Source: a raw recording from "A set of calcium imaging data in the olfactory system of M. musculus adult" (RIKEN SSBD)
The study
Two-photon GCaMP imaging in living adult mice of olfactory sensory neurons, their axon terminals in glomeruli, and mitral/tufted cells, comparing activity during nasal airflow (natural breathing, artificial sniffing or continuous flow) and during odors at several dilutions.

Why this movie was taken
It is one recording of many in a mixture and concentration series, not chosen for what it shows. It films mitral/tufted cells, inferred to be dendrites in glomeruli; GCaMP variant not recorded. Odor: valeraldehyde + amyl acetate 1:100000 (inferred from the label; proportions unknown), with periodic airflow, one artificial sniff per 0.6 s (inferred). No stimulus or breathing traces exist; first of six odor presentations is inferred at about 48 s, roughly frame 66. Both panels show the same 509 x 24 µm strip. Top: fluorescence (gray). Bottom: dF/F against the mean of 41-46 s: black no change, red +30%, yellow +80%, white +150% or more, blue -25%, cyan -50%; 4 µm blur, detector offset not subtracted. 188 frames, 0.106 s apart, each the mean of 3 scans, cover 41.0-60.8 s of a 315 s recording. No motion or bleaching correction.

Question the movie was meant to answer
Does mitral/tufted calcium signal change with sniff-paced airflow and around the inferred odor time, and if so where along the strip, in which direction and with what timing?

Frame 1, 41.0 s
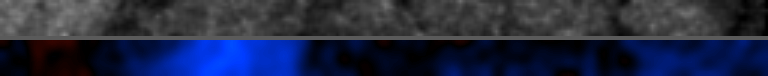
The strip probably crosses several glomeruli of the olfactory bulb, the neuropil balls where axons of sensory neurons sharing one odorant receptor excite the apical tufts of mitral and tufted cells. GCaMP reports calcium entering those tufts through synaptic input and back-propagating spikes, while periglomerular and short-axon cells can inhibit them. In other work, sensory neurons respond to the pressure of airflow as well as to odorants, so each sniff can drive some glomeruli without odor. The experiment asks how sniff-paced airflow, and later a valeraldehyde and amyl acetate mixture, change this output.

No odor is expected yet, so any activity now should be airflow-driven or spontaneous. Resting fluorescence forms textured patches tens of micrometres wide with darker gaps, consistent with tufts in neighbouring glomeruli separated by periglomerular tissue. One territory, beside the brightest patch at the strip's end, sits roughly 25% below its own 41-46 s mean; the patch at the opposite end is slightly low, a small part of the brightest patch slightly high, and the rest near its mean. That territory must therefore be brighter at other times in the baseline. It is probably between bouts of sniff-driven or spontaneous calcium entry, but one frame cannot separate that from inhibition or tissue movement.

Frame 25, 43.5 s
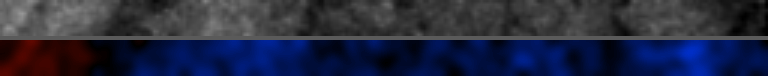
Before any expected odor, mitral/tufted tufts are already cycling between calcium entry and clearance, with different glomeruli at different phases. The territory beside the end patch goes through four full cycles: averaged over its area it peaks at 41.3, 41.9, 42.5 and 43.1 s, about 12 to 23% above its mean, and sinks 22 to 27% below it at 41.6, 42.3, 42.8-42.9 and 43.4 s. The steady 0.6 s spacing fits sniff-paced drive, probably through airflow-sensitive sensory axons. The middle of the strip follows more weakly, within about 5 to 13% of its mean.

The patch at the far end peaks about 0.1 s later, still low at 41.8 s when the territory is already high. The initially brightest patch runs nearly opposite, dimming at 41.4, 41.8 and 43.1 s and rising at 42.3 and 43.4-43.5 s. It may receive later excitation, or periglomerular inhibition while its neighbours are active. The same fine dendritic texture is present in bright and dim phases, so sideways movement is unlikely, although a small depth movement remains possible. The first note's inactive-phase reading is supported.

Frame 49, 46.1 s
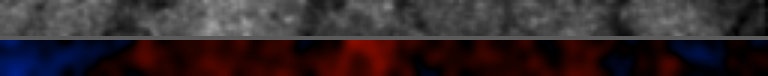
Still before the expected odor, the mitral/tufted tufts keep cycling across nearly the whole strip, and the territory beside the end patch has an unusually strong excitation. It peaks near +18% at 43.8 and 44.3 s and about +8% at 44.9 s, then goes from a -29% trough at 45.2 s to +37% at 45.4-45.5 s. The next peak, near 46.1 s, is only about +5%, so the drive, or the inhibition shaping it, varies from sniff to sniff while the 0.6 s timing holds. The middle glomeruli cycle with smaller swings, roughly 0.05 s later.

The far-end patch lags by about 0.1 s: it is still raised at 44.0 s, when the territory and the middle have fallen. The end patch is highest at 45.1-45.2 s, as its neighbour reaches its trough, so its near-opposition persists. Later sensory input or periglomerular inhibition could produce this.

The strong peak stays inside one territory's borders, which favors local calcium entry over tissue movement. Falls lasting 0.1 to 0.2 s are compatible with a fast indicator: GCaMP6f was reported to decay in about 150 ms in vivo (PMC7378796), although the variant here is unknown.

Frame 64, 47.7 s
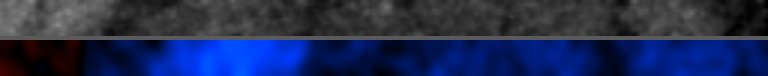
The mitral/tufted tufts still cycle on what looks like the airflow rhythm, with neighbouring glomeruli out of step, and no odor response is identifiable before the inferred onset near 48 s. The territory beside the end patch rises to about +15% at 46.7 s, falls to -29% by 47.0 s, recovers to about +12% at 47.2-47.4 s, then drops to -28% at 47.7 s, while the end patch stays roughly opposite. The far-end patch is raised when that territory is low (46.3, 46.9 s), supporting its later phase. The middle glomerulus is highest, near +10%, at 46.2 and 47.5 s, when the territory has already fallen to its mean, so it follows slightly later rather than sharing the territory's phase.

The last two troughs are equally deep, so nothing in this interval suggests suppression building toward the odor. The territory loses about a third of its fluorescence between 47.4 and 47.7 s while keeping the same fine texture, which calcium clearance can explain if the indicator is fast. At 47.7 s almost everything except the end patch is low, but the later glomeruli are then only reaching troughs of about 6 to 13%.

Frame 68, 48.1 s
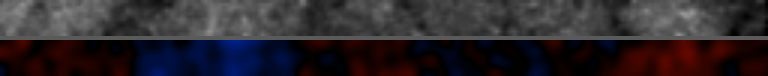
The mitral/tufted tufts complete another sniff-like cycle across the inferred odor onset, without a recognizable odor response. The territory beside the end patch climbs from about -28% to its mean at 47.8 s and roughly +18% at 47.9 s, then falls to about -6% by 48.1 s. This rebound begins before the inferred onset and is the size of earlier peaks, so the 47.7 s trough was not the start of lasting suppression.

The neighbouring middle glomerulus peaks at 48.0 s, near +12%, and the far-end patch stays 7 to 9% up at 48.0-48.1 s while the first territory is already falling, in keeping with its roughly 0.1 s lag. The end patch again runs opposite, lowest at 47.9-48.0 s.

The staggered peaks suggest differently timed sensory input or local inhibition in each glomerulus; a single rigid tissue shift would not easily produce them, although a small movement in depth cannot be excluded.

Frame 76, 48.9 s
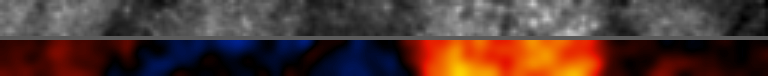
Mitral/tufted tufts in one stretch of glomerular neuropil are now strongly excited, the first candidate odor response. Between the middle of the strip and the far-end patch, about 115 µm of tufts goes from slightly below baseline at 48.8 s to about +30 to +65% at 48.9 s, with small bright puncta and sharp borders. A faint gap in its resting texture suggests two adjoining glomeruli.

Sensory axons tuned to the mixture probably released glutamate together, driving synaptic calcium entry and spikes. Arriving about 0.9 s after the inferred onset, this fits odor delivery plus a sniff, but one frame cannot show whether it lasts. Depth movement is an unlikely main cause, because the flanking tufts stay within their usual range.

The other tufts keep cycling: the territory beside the end patch troughs at 48.2 and 48.8 s and peaks at 48.5 s, the end patch runs opposite, and the far-end patch peaks at 48.6 s. The new response begins as that territory recovers from its trough, suggesting sniff gating.

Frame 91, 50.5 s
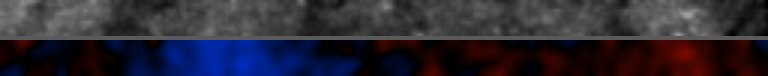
The two adjoining glomeruli fire a strong odor-like response and then quiet down, staying well up for just over 1 s. Their tufts climb from about +45% at 48.9 s to around +150% or more at 49.1-49.2 s, drop to +60% at 49.5 s, return to about that peak at 49.7-49.8 s, and fall to +58% at 50.0 s, +32% at 50.1 s and near baseline by 50.5 s. A thin process at their border with the middle glomerulus, probably a mitral/tufted dendrite, brightens twice with them and is back near its resting level by 50.5 s.

The response reaches further than these two. The far-end patch rises to about +35% at 49.2 s and +44% at 49.8 s, where its earlier peaks stopped at +20%, so it is probably driven by the odor too. The inner part of the end patch stays 6 to 19% up from 48.9 to 50.1 s, losing its usual troughs, a weaker sustained excitation.

In companion recordings of the same strip these regions respond again, and the two peaks, about 0.6 s apart, persist under continuous airflow. The 49.5 s dip therefore probably reflects pulsed odor arrival more than movement. The steep final decline is calcium clearing, through odor offset, adaptation or inhibition. The territory beside the end patch keeps swinging between about -16% and +26%, showing no lateral suppression.

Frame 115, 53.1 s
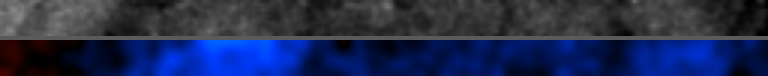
The odor-responsive tufts are quiet again and follow only the airflow-like rhythm, so the odor-like burst has ended without a second bout. The two adjoining glomeruli move only between about +10% (52.2 s) and -10% (51.3 s). Because they keep returning above baseline, they show no lasting post-odor inhibition, and the far-end patch and the end patch are likewise back within their earlier range.

The territory beside the end patch cycles hardest, reaching +24% at 51.5 s, -23% at 51.8 s, +28% at 52.6 s and -26% at 53.1 s. Peaks still come about every 0.6 s with much the same average swing as before the odor, so the sniff-paced drive probably persists. The far-end patch is slightly low while that territory is already high (51.4, 52.6 s) and follows it by about 0.1 s, with the middle and the odor glomeruli in between.

This staggered order suggests glomerulus-specific input timing or inhibition. The shared troughs at 51.8 and 53.1 s, which spare only the end patch, fit the overlap of these closely timed quiet phases and do not need a common movement.

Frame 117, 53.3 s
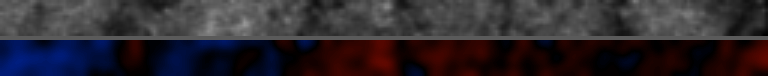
The mitral/tufted tufts come out of the shared trough in sequence, but the territory beside the end patch makes an incomplete sniff-like cycle. It recovers from -26% at 53.1 s to its mean at 53.2 s, then stalls slightly below it at 53.3 s. At the matching folded phase (47.9 and 48.5 s) it had peaked, so this cycle is weaker. Sensory drive may vary between sniffs, or local inhibition may have capped the rise.

The middle and the odor-responsive glomeruli nevertheless rise, to about +7% and +3% by 53.3 s, so the weak cycle is local rather than a missed sniff. The far-end patch, still about 10% low at 53.2 s, only then returns to baseline, fitting its usual lag. The end patch falls to about -10%, keeping its opposition.

A whole-field movement would not easily weaken one territory while its neighbours cycle normally, so this favors glomerulus-specific drive. The small rise in the odor glomeruli matches their ordinary swings, so it is not a second odor response.

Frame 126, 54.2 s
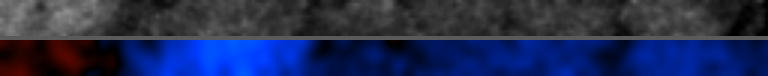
The mitral/tufted tufts return to full-size sniff-like cycling, with no renewed odor burst. The territory beside the end patch falls to about -32% at 53.6 s, one of its deepest troughs, rebounds to +17% at 53.8 s and is back near -28% by 54.2 s. This peak falls close to the folded 0.6 s phase of the peaks at 47.9 and 48.5 s, so the weak cycle at 53.3 s was probably a passing variation, not rhythm drift or lasting inhibition.

The far-end patch peaks near +12% at 53.4 s and is still raised at 53.5 s while that territory is already low, fitting its lag, but both are raised at 53.9 s, so the lag is not equally clear in every cycle. The end patch stays opposite, low at 53.9 s and near +10% at 54.1 s. The odor glomeruli vary only about 10% either way.

The territory loses a little over a quarter of its fluorescence between 53.9 and 54.1 s with its fine texture unchanged, a fall that calcium clearance can account for if the indicator is fast. The different glomeruli therefore most likely differ in the timing of sensory drive or inhibition.

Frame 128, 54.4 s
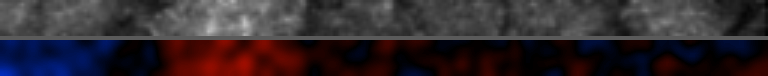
The mitral/tufted tufts begin the next sniff-like excitation, led by the territory beside the end patch. Its fluorescence rises by about half in two steps, from -28% at 54.2 s to its mean at 54.3 s and about +11% at 54.4 s, close to when a 0.6 s rhythm predicts its next peak. The odor-responsive glomeruli and the far-end patch are still about 6 to 12% low at 54.3 s and only reach baseline by 54.4 s. This staggered recovery fits airflow-sensitive sensory input reaching glomeruli with different delays or strengths, and it brings no second odor burst.

The end patch falls over the same steps, from about +5% to -9%. Its decline starts while the neighbouring territory is only back at its mean, so inhibition triggered by that neighbour's peak is less likely than separately timed input. The territory brightens within its own borders and keeps its fine texture, and a rise this quick is plausible for calcium entry, so movement need not be invoked, though a small depth component cannot be ruled out.

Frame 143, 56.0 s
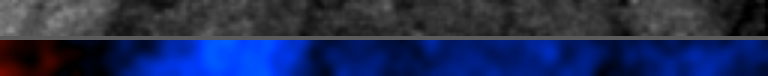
The mitral/tufted tufts run through more sniff-like cycles without a second odor burst, and the share of excitation shifts from cycle to cycle. The territory beside the end patch falls from +11% at 54.4 s to about -26% at 54.9 s, reaches only about +7% at 55.1 s, drops to -28% at 55.4 s, recovers to +15% at 55.6 s and is down at -29% by 56.0 s. Troughs and peaks keep the 0.6 s rhythm, so the 55.1 s excitation was weaker, not mistimed.

The middle glomerulus reaches about +12% in that weak cycle, at 55.1-55.2 s, more than the territory. In the next cycle the territory leads again and the middle peaks near +10% at 55.7 s, slightly later. The territory therefore does not dominate every cycle. The far-end patch is still low at 55.0 s but about 6% up at 55.2 and 55.8 s, keeping its lag.

At 56.0 s nearly every glomerulus dims together and the end patch rises only slightly. This is the overlap of quiet phases that differ by less than 0.1 s, with the deepest loss still confined to one territory.

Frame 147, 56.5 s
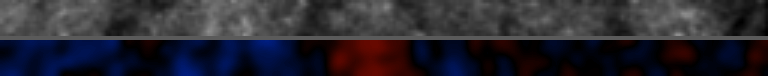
The mitral/tufted tufts go through most of one sniff-like cycle, and the middle glomerulus holds its excitation longest. The territory beside the end patch climbs from about -29% at 56.0 s to near its mean at 56.1 s, peaks near +15% at 56.2 s and is down to about -6% by 56.5 s, close to when the 0.6 s rhythm predicts. It again swings most.

The middle glomerulus reaches only about +5% at 56.2 s but stays near +8% at 56.4 and 56.5 s, while tufts on both sides fall. That plateau, confined to one glomerulus, suggests later or longer sensory input, or weaker local inhibition; uniform depth movement would not readily produce it. The far-end patch, still low at 56.1 s, peaks weakly at 56.4 s, keeping its lag, and the end patch stays opposite.

The odor-responsive glomeruli reach only about +7%, so there is no second odor burst.

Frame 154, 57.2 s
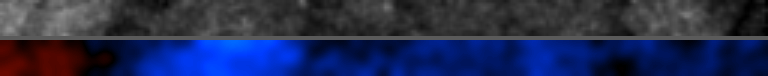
The mitral/tufted tufts complete one full sniff-like cycle here, followed frame by frame rather than by folding. The territory beside the end patch bottoms near -23% at 56.6 s, recovers to -13%, jumps to about +10 to +12% at 56.8-56.9 s, then falls through -4% and -11% to about -27% at 57.2 s. The 0.6 s between troughs matches the inferred sniff period.

The far-end patch is delayed in both directions, lowest at 56.7 s and highest, near +10%, at 57.0 s. It is still raised at 57.1 s, when the territory has already dropped. This 0.1 s lag supports glomerulus-specific timing of airflow-driven input, since one rigid depth shift would not easily delay both trough and peak. The end patch stays opposite.

The middle glomerulus peaks with the territory at 56.9 s, so its plateau at 56.4-56.5 s does not occur in every cycle. The odor glomeruli stay within about 13% of baseline, showing no second burst.

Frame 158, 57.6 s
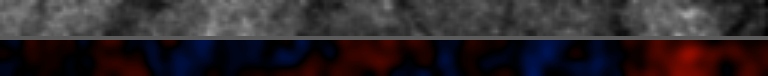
The mitral/tufted tufts pass through another sniff-like excitation, which appears as a sequence across the glomeruli. The territory beside the end patch rises from about -27% at 57.2 s through -9% and +9% to a peak near +11% at 57.5 s, roughly 0.6 s after its last peak, then drops just below its mean by 57.6 s. The middle glomerulus only crosses its mean at 57.4 s, reaches about +10% at 57.5 s and is still slightly raised at 57.6 s.

The far-end patch bottoms at 57.3 s and is still rising, near +8%, at 57.6 s as the territory falls. This repeats its 0.1 s lag, supporting airflow-driven input with glomerulus-specific timing. A rigid depth shift would not easily stagger the changes, though uneven tissue movement could.

The end patch runs opposite, lowest at 57.4-57.5 s. The odor glomeruli stay within about 13% of baseline, so the odor-like burst has not returned.

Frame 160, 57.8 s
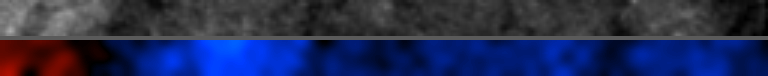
The mitral/tufted tufts drop into the quiet phase of another sniff-like cycle, this time almost everywhere along the strip. The territory beside the end patch falls from just below its mean at 57.6 s to about -18% at 57.7 s and -26% at 57.8 s, 0.6 s after its last trough. The middle and odor-responsive glomeruli sink more mildly, to about -8 to -12%.

The far-end patch is still near +8% at 57.6 s, is back about its mean at 57.7 s and reaches -13% only at 57.8 s. It again follows the territory by roughly 0.1 s, consistent with later airflow-driven input.

The end patch rises to about +10 to +15% at 57.7 s, but is already easing at 57.8 s while its neighbour still falls. Its opposition is therefore not an exact mirror, which weakens simple release from neighbour-driven inhibition. The dimming is widespread but unequal in size and timing, as expected if each glomerulus clears calcium after its own input.

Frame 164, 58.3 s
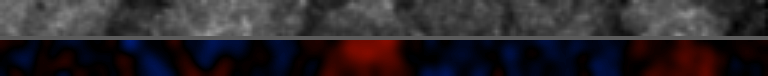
The mitral/tufted tufts go through another sniff-like excitation, and the middle and far-end glomeruli hold it longer than the territory beside the end patch. That territory jumps from about -26% at 57.8 s to +3% at 57.9 s, peaks near +17% at 58.0 s, roughly one sniff period after its last peak, and is back around its mean by 58.3 s. The far-end patch is still low at 57.9 s and peaks near +14% at 58.2 s, repeating its 0.1 s lag.

The middle glomerulus reaches +17 to +18% at 58.0-58.2 s, its strongest excitation so far, and is still about +9% at 58.3 s. With its late signal at 56.5 s, this suggests a plateau that recurs in some cycles, probably reflecting later or longer airflow-driven input, or weaker inhibition.

The territory's rise and gentler fall suit calcium entry and clearance, and its fine texture is unchanged throughout. The end patch stays opposite, and the odor glomeruli only regain baseline.

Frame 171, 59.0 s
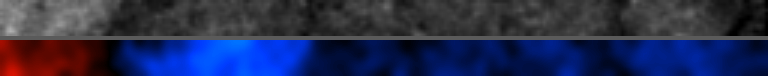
The mitral/tufted tufts complete another sniff-like cycle, with excitation passing from the territory beside the end patch to the rest of the strip. That territory dips to about -19% at 58.4 s, jumps from -11% at 58.5 s to about +14% at 58.6-58.7 s, then declines stepwise through its mean to about -30% at 59.0 s. Peak and troughs again fall about 0.6 s apart.

The far-end patch is lowest at 58.5 s, still low at 58.6 s and raised at 58.7-58.8 s, repeating its 0.1 s lag. The middle and odor-responsive glomeruli also peak at 58.8 s, near +7 to +9%, which fits later airflow-driven input rather than a second odor burst. The middle glomerulus is back at its mean by 58.9 s, so its late plateau does not occur in every cycle.

The territory's quick rise and slower fall suit calcium entry and clearance. At 59.0 s the rest of the strip is low by only 6 to 13%, with the end patch up about 10 to 14%.

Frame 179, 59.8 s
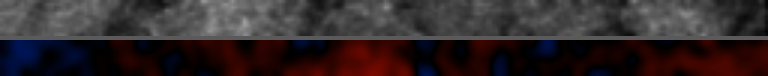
The mitral/tufted tufts pass through one unusually strong sniff-like excitation and then a smaller one. The territory beside the end patch recovers slightly, from about -30% at 59.0 s to -15% at 59.1 s, then jumps to +25 to +30% at 59.2-59.3 s, one of its largest peaks. It falls to +7% by 59.4 s and -13% by 59.5 s.

The far-end patch instead peaks near +11% at 59.4 s and is still slightly raised at 59.5 s, keeping its lag and supporting glomerulus-specific timing of airflow-driven input. The middle and odor glomeruli barely exceed their means in this cycle, so the strong excitation belongs to one territory, which favors local calcium entry over movement of the tissue.

By 59.8 s that territory is only about 3% up, while the middle glomerulus reaches +8%, so drive is shared differently from sniff to sniff. The end patch is already back above its mean at 59.4 s, before its neighbour has fallen to baseline, again an inexact opposition. The odor glomeruli stay within about 10% of baseline, showing no renewed odor burst.

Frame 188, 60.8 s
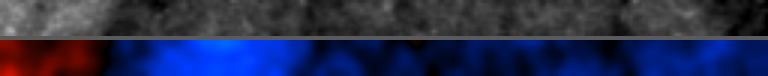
The mitral/tufted tufts end the movie still cycling at about the sniff rate, with no second odor burst. The territory beside the end patch makes only weak peaks, about 2 to 4% above its mean at 60.0 and 60.5 s, between troughs of -23% at 60.2-60.3 s and -28% at 60.8 s. The middle glomerulus exceeds it in both cycles, reaching +15% and +10%, so the sniff-paced drive persists but is shared differently. The far-end patch is near +17 to +19% at 60.0-60.1 s and slightly raised at 60.7 s, when that territory is already falling or low, so its lag persists and supports separately timed airflow-driven input.

Between 60.1 and 60.2 s most tufts dim, but unequally: about a sixth in the territory and the far-end patch, a tenth in the middle and odor glomeruli, and not at all in the end patch. This fits each glomerulus clearing its own calcium, though small movement cannot be excluded. The odor glomeruli stay within about 10% of their mean.

Overall, the rhythm precedes and outlasts the inferred odor. The burst just over 1 s long in two adjoining glomeruli, with smaller rises in the far-end patch and the inner end patch, stands apart as odor-like. Without a breathing or stimulus trace, neither link is proven by this recording alone.

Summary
Airflow and odorants excite olfactory sensory neurons, whose axons drive mitral/tufted tufts in receptor-specific glomeruli; GCaMP reports the resulting calcium, which local interneurons can limit. From 41.0 s, before any expected odor, the tufts cycled every 0.60 s. The territory beside the end patch swung most, typically about 40% from trough to peak and from -32% to +37% at its extremes. The middle and later odor-responsive glomeruli followed by about 0.05 s with smaller swings, the far-end patch by about 0.1 s, and the end patch ran nearly opposite, almost half a cycle away. At 48.9 s, about 0.9 s after the inferred odor onset, some 115 to 125 µm of neuropil, probably two adjoining glomeruli, rose by 30 to 65%. It reached about +150% or more at 49.1-49.2 and 49.7-49.8 s, with a dip to +60% between, and was near baseline by 50.5 s. The far-end patch rose with it, to +35 and +44%, about double its usual peaks, and the inner part of the end patch stayed 6 to 19% up. Cycling continued to 60.8 s, with strong and weak cycles, but without a second burst or lasting suppression.

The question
The movie answers most of it. Rhythmic change at the inferred sniff period is clear across the strip, in both directions and with a stable order of timing. In a companion recording of the same strip under continuous airflow the 0.6 s rhythm all but vanishes, from about 40% to 1% in the strongest territory, so it depends on pulsed airflow. Movement is a weaker explanation than it first seemed: locked sideways shifts are below about 0.2 µm, the fine texture is the same in bright and dim phases, changes follow glomerular borders, and the falls are no faster than reported GCaMP6f decay of about 150 ms (PMC7378796) would allow. Airflow-locked depth movement of small size is still not excluded, because continuous flow would abolish it too. Around the inferred odor time, two glomeruli respond strongly, the far-end patch clearly and the inner end patch weakly; the neighbouring territory and the middle stay in their usual range. The same regions respond at the same time in a second periodic recording and under continuous airflow, which makes an odor response convincing, although no stimulus trace proves it.

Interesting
1. The end patch cycles nearly opposite its neighbour. In other work mitral and tufted cells lock to different sniff phases without odor (PMC7378796), so a late input, a different cell mix or phasic inhibition could explain it; its decline can start before the neighbour peaks. I am confident of the opposition and that it needs pulsed airflow, moderately that it is neural. Test: image a calcium-insensitive fluorophore alongside GCaMP, vary the sniff period, then block GABA receptors.

2. The far-end patch lags by about 0.1 s in nearly every cycle. Sensory axons there may be activated later or more slowly by airflow. I am confident of the lag, fairly sure of a neural origin. Test: record sensory axon terminals in the same glomeruli with an airflow trace, and see whether the lag is inherited or made in the bulb.

3. The strongest odor-like response comes from glomeruli that follow airflow weakly, while the glomerulus with the largest airflow rhythm shows no clear odor response. Airflow and odor sensitivity may be separate. The two peaks of the burst remain about 0.6 s apart under continuous airflow, so pulsed odor delivery probably sets them as well as sniffing. I am confident of the contrast here, not of its generality. Test: compare all six presentations, each component alone, several dilutions, and a measured odor time course.

